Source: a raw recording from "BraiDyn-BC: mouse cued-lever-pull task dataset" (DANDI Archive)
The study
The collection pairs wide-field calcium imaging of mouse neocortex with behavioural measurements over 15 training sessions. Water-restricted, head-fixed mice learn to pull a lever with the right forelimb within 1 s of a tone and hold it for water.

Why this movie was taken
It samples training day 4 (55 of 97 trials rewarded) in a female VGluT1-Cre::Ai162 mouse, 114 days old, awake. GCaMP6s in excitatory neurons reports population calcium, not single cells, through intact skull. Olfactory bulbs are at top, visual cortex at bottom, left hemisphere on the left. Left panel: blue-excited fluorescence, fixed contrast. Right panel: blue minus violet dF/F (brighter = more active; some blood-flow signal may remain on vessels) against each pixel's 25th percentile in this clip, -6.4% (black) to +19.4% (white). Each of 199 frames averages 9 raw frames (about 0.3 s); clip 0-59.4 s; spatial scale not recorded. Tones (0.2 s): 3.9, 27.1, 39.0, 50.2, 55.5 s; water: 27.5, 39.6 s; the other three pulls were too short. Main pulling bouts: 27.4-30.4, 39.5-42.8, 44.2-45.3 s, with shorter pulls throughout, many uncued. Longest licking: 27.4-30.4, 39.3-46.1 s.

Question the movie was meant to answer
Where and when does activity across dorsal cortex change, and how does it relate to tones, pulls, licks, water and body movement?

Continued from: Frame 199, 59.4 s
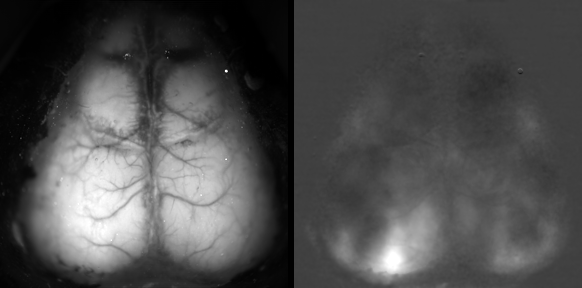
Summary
Dorsal cortex moved through recurring regional states, reported by GCaMP6s in pooled excitatory neurons. In one, limb somatosensory cortex was active on both sides (0.0, 5.1, 10.5, 18.9, 28.8-34.5, 42.0-43.8, 51.3 and 57.6 s). It tended to follow frontal motor activity, forelimb cortex by about 0.3 s and the medial, probably hindlimb, patch by about 0.9 s, as expected if motor drive produces movement and the limbs and posture then send feedback. In another, visual cortex took over, then frontal cortex joined, while limb cortex lay relatively quiet (24.0-24.3, 36.0-36.3, 49.8-50.1 s). Frontal surges without strong limb recruitment differed in setting: 14.7 s came with a brief uncued pull, 24.3 s with no recorded action and 36.3 s with licking. The rewarded trials (27.1, 39.0 s) engaged frontal, anterolateral and limb cortex, and limb activity lasted several seconds. The final unrewarded trial also did so, before limb cortex gave way to left-dominant visual activity at 59.4 s. The abrupt, cortex-wide rises (9.6, 14.7, 18.0, 36.3 s) appear at nearly full size in the blue-excited fluorescence with little change in the violet reference, so they are probably mostly neural; the midline sinus, and some deep troughs, remain open to blood-flow or motion effects.

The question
The movie answers this partly. Where and when activity changed is fairly clear: limb, visual and frontal regions switched within seconds, often without a tone or water. Averaged in 2 s steps, frontal and forelimb cortex tracked load-sensor body movement closely (rank correlation about 0.8), the medial limb patches less (0.6) and visual cortex least (0.4). Frontal and limb signals were roughly three times higher in frames with a pull or lick than without. Licking accompanied frontal rises at 3.6, 9.6 and 36.3 s, and uncued pulls those at 13.8, 14.7 and 18.0 s. Limb activity was mostly bilateral, outlasted several pulls and persisted without water at 57.0-58.2 s, fitting whole-body movement better than right-forelimb drive or reward. Left forelimb cortex led briefly at 9.6-10.2, 18.0-19.2 and 27.3-27.6 s, but the right exceeded it at 5-6, 40-44 and 56-57 s. No distinct tone response appeared. Frontal activity at 26.7 and 54.3 s preceded the tone and any recorded lick or pull. Tone, pull, lick and water overlap too closely to separate, and the load sensor does not tell which body part moved.

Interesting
1. Left and right visual cortex repeatedly uncoupled: right-dominant at 9.3 s, left-dominant at 14.4 s, a deep left trough at 21.3 s and a left focus at 59.4 s, yet matched at 36.0 s. Their correlation over the clip was 0.56, against 0.96 for the limb patches and about 0.8 for visual cortex in two other sessions of this mouse. The uncoupling is convincing; its cause, perhaps eye movement, lateralised input or spontaneous drive, is not. Pupil tracking, and recording in darkness, would separate these.

2. Limb cortex often formed dark islands while visual or frontal cortex was active, then the pattern reversed. The opposition is relative: the raw limb and visual signals were weakly positively correlated (0.33), and became negative only once the whole-cortex mean was removed, a step that itself favours negative values. The islands sometimes lay above baseline. Competition between body-directed and visual or internal states is therefore only a possibility, and delayed blood flow may deepen the troughs. Body video, whole-session analysis and electrode recordings could test it.

3. The olfactory bulbs rose and fell together and followed limb cortex closely (correlation 0.78 at a lag of about 0.3 s), raised at 0.0 and 11.4 s and low at 14.4 and 21.3 s. The link was weaker, about 0.5, in two other sessions. Sniffing linked to movement is a tentative explanation. A nasal thermistor would test it.

